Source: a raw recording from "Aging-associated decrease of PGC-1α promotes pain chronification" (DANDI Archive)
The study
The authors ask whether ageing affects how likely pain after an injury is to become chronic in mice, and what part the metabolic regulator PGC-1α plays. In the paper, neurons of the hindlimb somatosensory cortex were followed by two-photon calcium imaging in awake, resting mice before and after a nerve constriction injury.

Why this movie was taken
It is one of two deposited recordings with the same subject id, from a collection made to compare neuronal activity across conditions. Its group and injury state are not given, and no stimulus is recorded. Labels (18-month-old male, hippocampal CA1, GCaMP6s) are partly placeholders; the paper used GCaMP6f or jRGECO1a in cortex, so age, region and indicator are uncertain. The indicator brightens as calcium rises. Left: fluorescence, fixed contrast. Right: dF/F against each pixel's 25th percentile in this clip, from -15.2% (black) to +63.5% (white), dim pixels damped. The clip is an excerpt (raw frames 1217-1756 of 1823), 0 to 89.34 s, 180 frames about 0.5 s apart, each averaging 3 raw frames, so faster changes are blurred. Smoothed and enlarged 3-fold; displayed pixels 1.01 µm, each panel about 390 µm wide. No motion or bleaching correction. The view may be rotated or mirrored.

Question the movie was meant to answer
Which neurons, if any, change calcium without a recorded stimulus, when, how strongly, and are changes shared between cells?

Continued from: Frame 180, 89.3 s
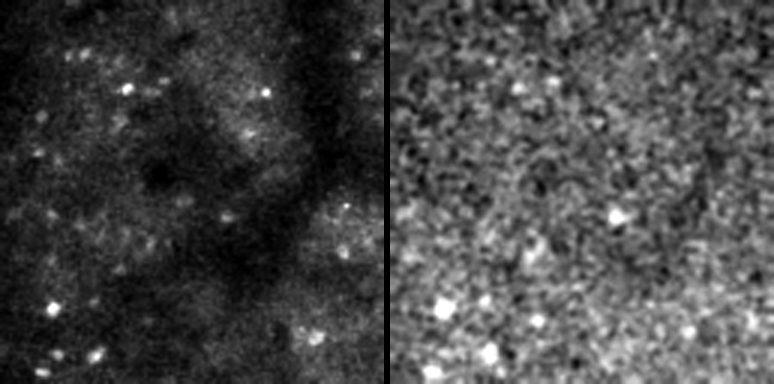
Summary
Neurons in this resting mouse fire sparsely and intermittently. Spiking lets calcium in, the indicator brightens, and pumps and buffers clear the calcium, usually over about one to two seconds here. The upper-left neuron fires most often: peaks near 0.5, 4, 8, 9.5, 14, 18.5 and 22 s, a silence from 24 to 31 s, more peaks at 32.9, 34.9, 37.4, 38.9 and 40.9 s, then near-silence until a sustained episode from 83.4 s to the end, probably of repeated bursts. The bottom-left cell is active around 4 s, almost continuously from 9.5 to 18.5 s, at 55.4-56.4 s and again at the end. The top-centre cell is active at 4-4.5 and 11-15.5 s; a different neuron, 40 µm from the upper-left one, is active at 32.4-35.9 s. A spot at the right-hand patch edge brightens more than ten times. A lower-left group is active around 45 and 53 s, and many scattered cells rise at 81.4-82.4 s and from 87.8 s. Neuropil also brightens and dims within half a second, often oppositely in the upper and lower fields. Movement or an optical change probably explains much of this, though common input or arousal may contribute.

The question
Partly answered. Several neurons change calcium without a recorded stimulus, most securely the upper-left neuron (for example 9.5, 32.9, 37.4 and 83.4-89.3 s, by 45-60% or more) and the bottom-left cell (9.5-18.5 and 55.4-56.4 s, up to about 50-60%). The strongest soma signals reach the bright end of the display, so peaks above 63.5% could be clipped; spike number cannot be inferred. Many events are private. Others are shared: the lower-left cells at 45.4 and 52.9 s, with the same small cell leading both times; scattered cells at 81.4-82.4 s, some outlasting the haze; and ten or so cells by 89.3 s. Sideways shifts stay within about 1 µm, too small to explain the large soma signals, and somata change relatively little with a few micrometres of axial motion [PMC7318612]. But depth was not measured, and the two widest events coincide with field brightening, so shared firing is likely rather than proven. The haze alone is poor evidence: upper and lower fields vary almost independently and faster than in the other recording from this subject id, where background changes are slower and more uniform. The clip cannot show whether age, injury or PGC-1α alters activity.

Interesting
First, lower-left neurons co-activate repeatedly, with membership that varies, and take part in the wider events near the end. They may share input and form a loose local ensemble. Confidence is low to moderate. Motion-corrected recordings with a calcium-independent reference label, neuropil subtraction and time-shuffled correlations would test this.

Second, the upper-left neuron changes from bursts every few seconds, through forty seconds of near-silence, to about six seconds of raised calcium after 83.4 s. Changing input, changing excitability or slower calcium clearance could contribute. I am fairly sure of the pattern, but not the cause. Simultaneous cell-attached recording would separate continued spiking from slow clearance, and tracking running, whisking and pupil would test arousal.

Third, the bright soma at the dark band and the lower-right soma stay bright with few convincing transients. They may express much indicator, hold high resting calcium, or fire so steadily that the baseline hides it. The steadiness is fairly secure, apart from slow drifts; its meaning is a guess. A reference fluorophore could assess expression, lifetime imaging with a suitable sensor could measure resting calcium, and electrical recording could detect tonic firing.

